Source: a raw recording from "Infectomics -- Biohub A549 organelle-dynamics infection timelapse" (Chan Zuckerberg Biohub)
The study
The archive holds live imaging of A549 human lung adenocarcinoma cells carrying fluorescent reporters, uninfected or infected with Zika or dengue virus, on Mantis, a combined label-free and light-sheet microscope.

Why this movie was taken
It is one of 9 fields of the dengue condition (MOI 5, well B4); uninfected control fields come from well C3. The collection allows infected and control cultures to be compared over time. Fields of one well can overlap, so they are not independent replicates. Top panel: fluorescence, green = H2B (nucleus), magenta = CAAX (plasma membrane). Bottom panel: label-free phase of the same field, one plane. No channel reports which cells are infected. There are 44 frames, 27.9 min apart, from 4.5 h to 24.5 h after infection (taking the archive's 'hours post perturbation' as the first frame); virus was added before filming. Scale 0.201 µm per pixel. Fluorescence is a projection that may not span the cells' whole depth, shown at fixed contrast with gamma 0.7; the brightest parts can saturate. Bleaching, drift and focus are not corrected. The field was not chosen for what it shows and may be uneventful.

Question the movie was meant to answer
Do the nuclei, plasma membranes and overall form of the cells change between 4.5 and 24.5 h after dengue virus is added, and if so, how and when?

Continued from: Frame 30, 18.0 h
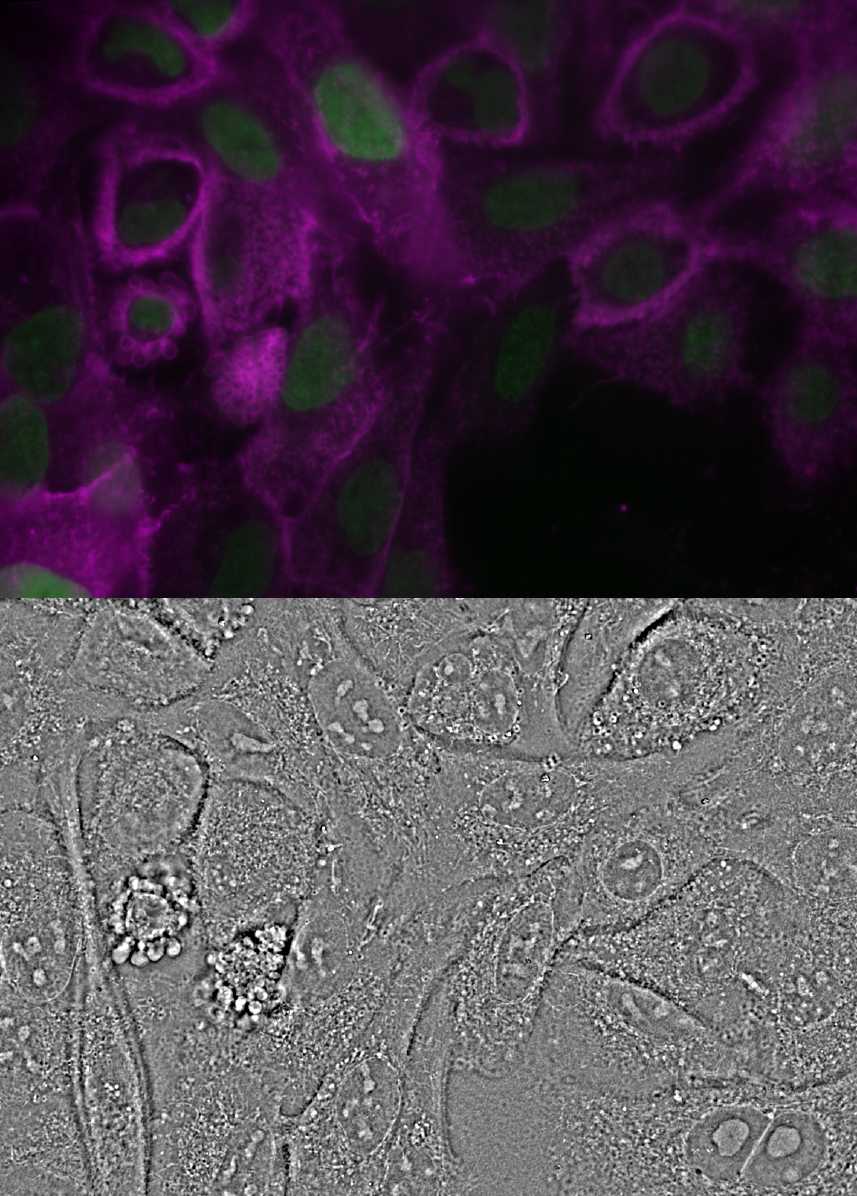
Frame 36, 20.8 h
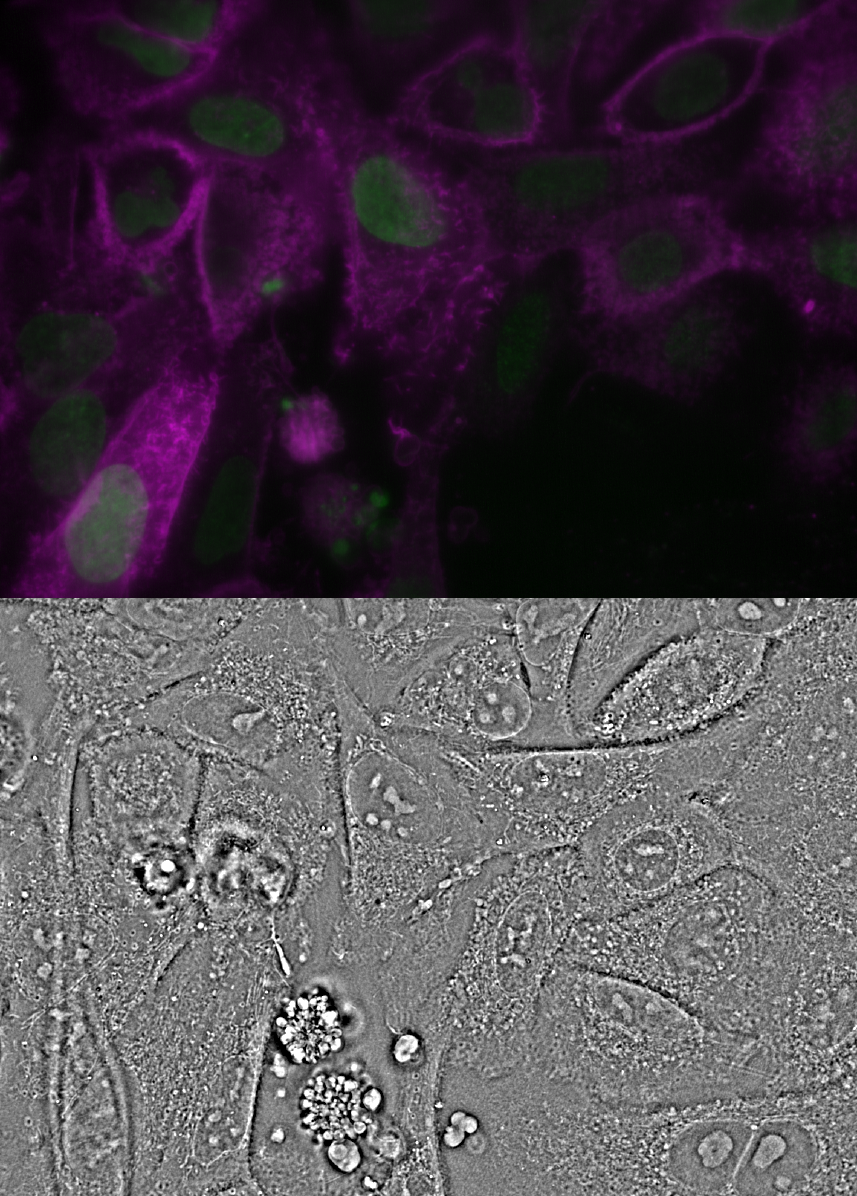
Apoptosis spreads, making five deaths in about three hours, one of them away from the first pair. At the left edge, roughly 45 µm from the nearest corpse, a dim-H2B cell is spread at 18.5 h and a blebbing mass at 18.9 h; a compact H2B clump shows in it by 20.3 h. The cell touching the first corpse keeps a smooth nucleus until 19.4 h, but by 19.8 h it is a blebbing mass tethered by CAAX strands. The cell below it is spread at 19.8 h, shows a ring of H2B amid blebs at 20.3 h and scattered compact H2B clumps by 20.8 h. That sequence fits chromatin condensing against the envelope before the nucleus breaks up. Small dense H2B pieces also sit beside the earlier corpses, supporting nuclear breakdown over focus loss alone. Those corpses lose CAAX and coarsen in phase, probably lifting off or undergoing secondary necrosis.

The surviving sheet partly re-covers the gap: a CAAX-bright cell extends into it as a spindle, and the cell with the large bright nucleus moves toward it.

Four of the five deaths are close together, so death signals or lost contacts could contribute, but the separate fifth favours a cause acting more widely. The timing suits dengue, yet both mitotic sisters remain spread, and only the control fields could test the link.

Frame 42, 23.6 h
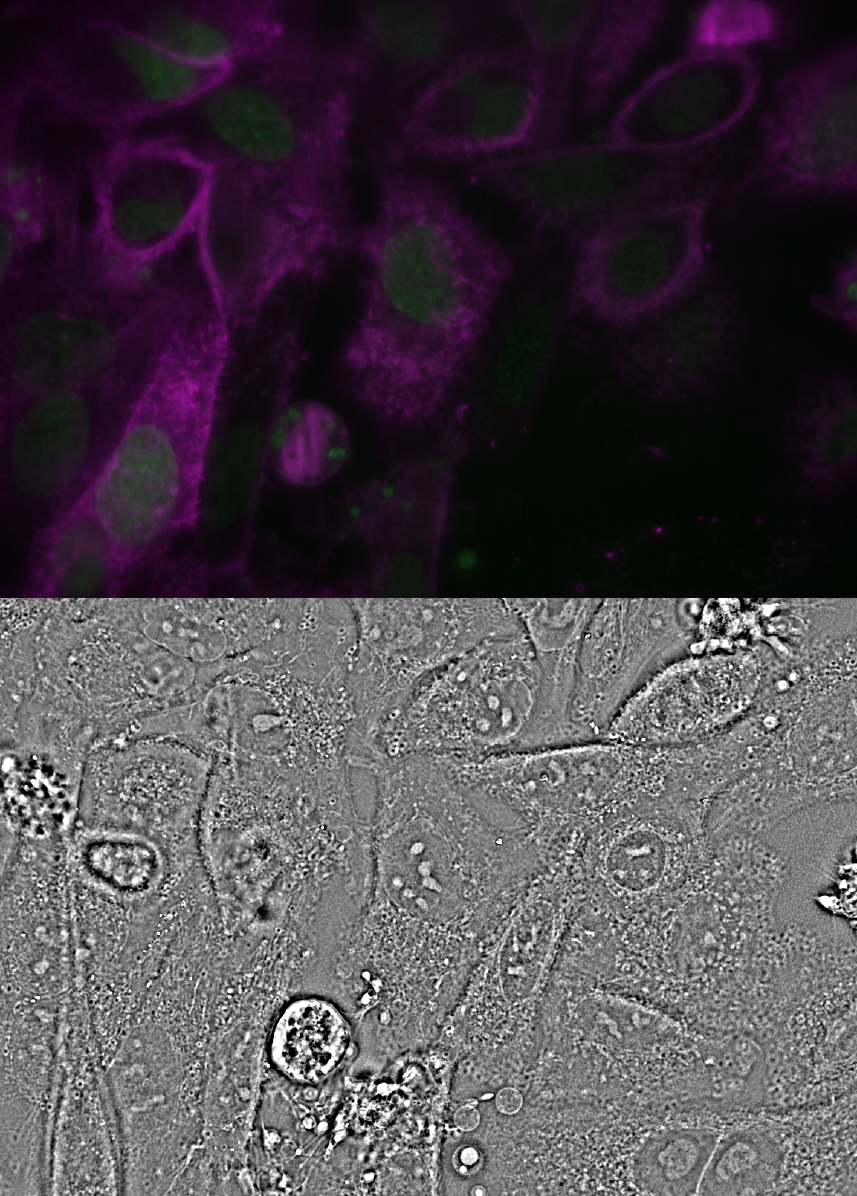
Apoptosis moves to its terminal stage and breaks out at more sites. The upper of the two later corpses swells within one step: separate blebs at 21.2 h become a smooth balloon by 21.7 h, with a thin CAAX rim around a shrunken CAAX-bright core and condensed H2B clumps in the clear space between. Failing ion control and water entry, or fusing blebs, would explain this and fit secondary necrosis. The corpse below disintegrates instead, dispersing its H2B pieces. Of the first two corpses, one compacts and the other fades in phase over spread neighbours, perhaps through lysis or engulfment.

Two more cells die within the same 28-minute step. At the upper edge a blebbing, CAAX-bright mass appears by 22.2 h where a nucleus had been visible. At the right edge a cell with a smooth nucleus at 21.7 h has pulled off the substrate by 22.2 h into a CAAX-bright, blebbed body, which later shows compact H2B and leaves a bare gap. Death is therefore not confined to one cluster.

The surviving sheet stays in interphase, and the cell with the large nucleus migrates about 15 µm into the gap. Widening death suits late dengue infection, but phototoxicity remains possible.

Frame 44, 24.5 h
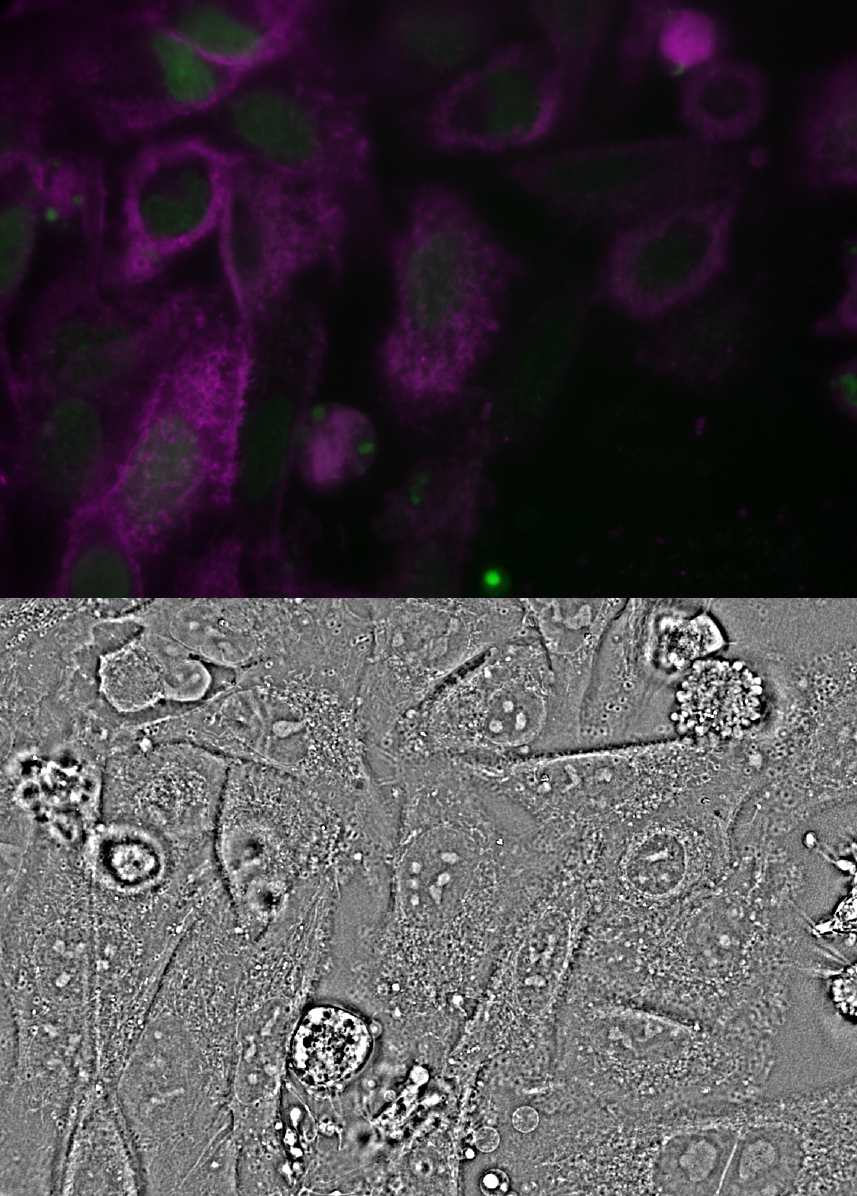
Two further apoptoses join the late wave. Touching the upper-edge corpse, a CAAX-rimmed cell about 30 µm long at 23.6 h has collapsed by 24.0 h into a ball about 20 µm across, studded with blebs, and by 24.5 h it has shrunk to about 17 µm. Its H2B shows no metaphase plate, so actomyosin contraction in a dying cell fits better than mitotic rounding. At the right edge, one daughter of the 16.1-17.1 h mitosis beside the low-reporter area, spread until 23.6 h, is rounded and blebbing at 24.0 h with condensed H2B clumps at 24.5 h. Its sister stays attached. The swollen corpse keeps its H2B clumps, so it has not yet dispersed.

Most visible survivors stay spread in interphase. The finer CAAX mesh over one nucleus probably reflects focus on surface folds. An upper-left cell gains smooth, bulging lobes, but its H2B is intact, so its fate is open.

Over 20 h, lasting harm appears only from about 17.5 h, as scattered apoptosis rather than a uniform nuclear or membrane change. Three uninfected fields filmed the same way keep dividing and show no new blebbing deaths, which favours dengue over light damage or chance, although they come from a single, sparser well and no channel marks the infected cells.

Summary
A549 cells form a motile sheet whose contacts balance adhesion against actomyosin pull. Early on, borders retract and reseal, and large, probably fluid-filled vacuoles briefly dent two nuclei, which recover by 5.9 h. From 6.8 to 17.5 h at least six cells enter mitosis. Most share out their H2B, but the brightest cell (11.0-11.5 h) leaves nearly all of it in one daughter and a micronucleus-like body in the other. From 17.5 h apoptosis becomes the main change: cells shrink, bleb and break up their chromatin. Five cells die by 20.8 h, four of them neighbours, starting with the H2B-rich daughter, and the fifth at the left edge (18.9 h). At least four more follow: one each at the upper and right edges at 22.2 h, and two at 24.0-24.5 h. Corpses swell, disperse or compact while survivors migrate into the gap. At 24.5 h most visible survivors remain spread with interphase nuclei. Both reporters dim steeply early on in uninfected fields too, so this is mainly imaging, probably bleaching, not infection.

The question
Yes, some cells change, and comparison with controls favours dengue as the cause without proving it. Up to 17.1 h, nuclear and membrane changes fit motility and division, apart from one missegregation (11.0-12.4 h). Lasting harm starts at 17.5-18.0 h and widens through 18.9-20.8 h and 22.2-24.5 h, as apoptosis of individual cells: nuclei condense and fragment, and CAAX membranes bleb. Survivors show no uniform nuclear or membrane change, though bleaching and focus could hide subtle ones. Three uninfected C3 fields, filmed and dimming in the same way, keep dividing with no new blebbing deaths to 24.5 h, whereas a second field of the dengue well also loses many cells by blebbing from about 17 h. Phototoxicity or chance alone is therefore less likely. The comparison rests on one well each, the control is sparser, and no channel shows infection, so replicate wells and staining for dengue antigen are needed.

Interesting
1. One mitosis gave daughters with very unequal H2B (11.5 h). The H2B-rich daughter died at 17.5 h, while its sister, with only a micronucleus-like body, stayed spread to 24.5 h. In other cells chromosome missegregation can trigger p53-dependent death after mitosis [PMC4506520]. The unequal division is clear; a monopolar spindle is a guess, as is any role in the death. Imaging spindles and kinetochores, and scoring the fates of such daughters in control and infected wells, would test both.

2. Three of the nine deaths were daughters of mitoses seen in this movie (11.5, 13.3 and 17.1 h), and each time the sister stayed spread. Four deaths adjoined one another, but the others were scattered along the edges. Recent division, unequal viral load, death signals or lost contacts might explain this better than inheritance alone. Confidence is low with so few cells. Spatial and lineage statistics across wells, a live infection reporter and caspase or TNF/TRAIL inhibition could separate these.

3. Adjoining corpses ended differently: one ballooned at 21.7 h and kept H2B clumps to 24.5 h, while the other disintegrated. The difference is clear, but secondary necrosis is only probable. A caspase-3 reporter with a membrane-impermeant dye would show when each membrane failed, and whether gasdermin E or NINJ1 loss prevents it.

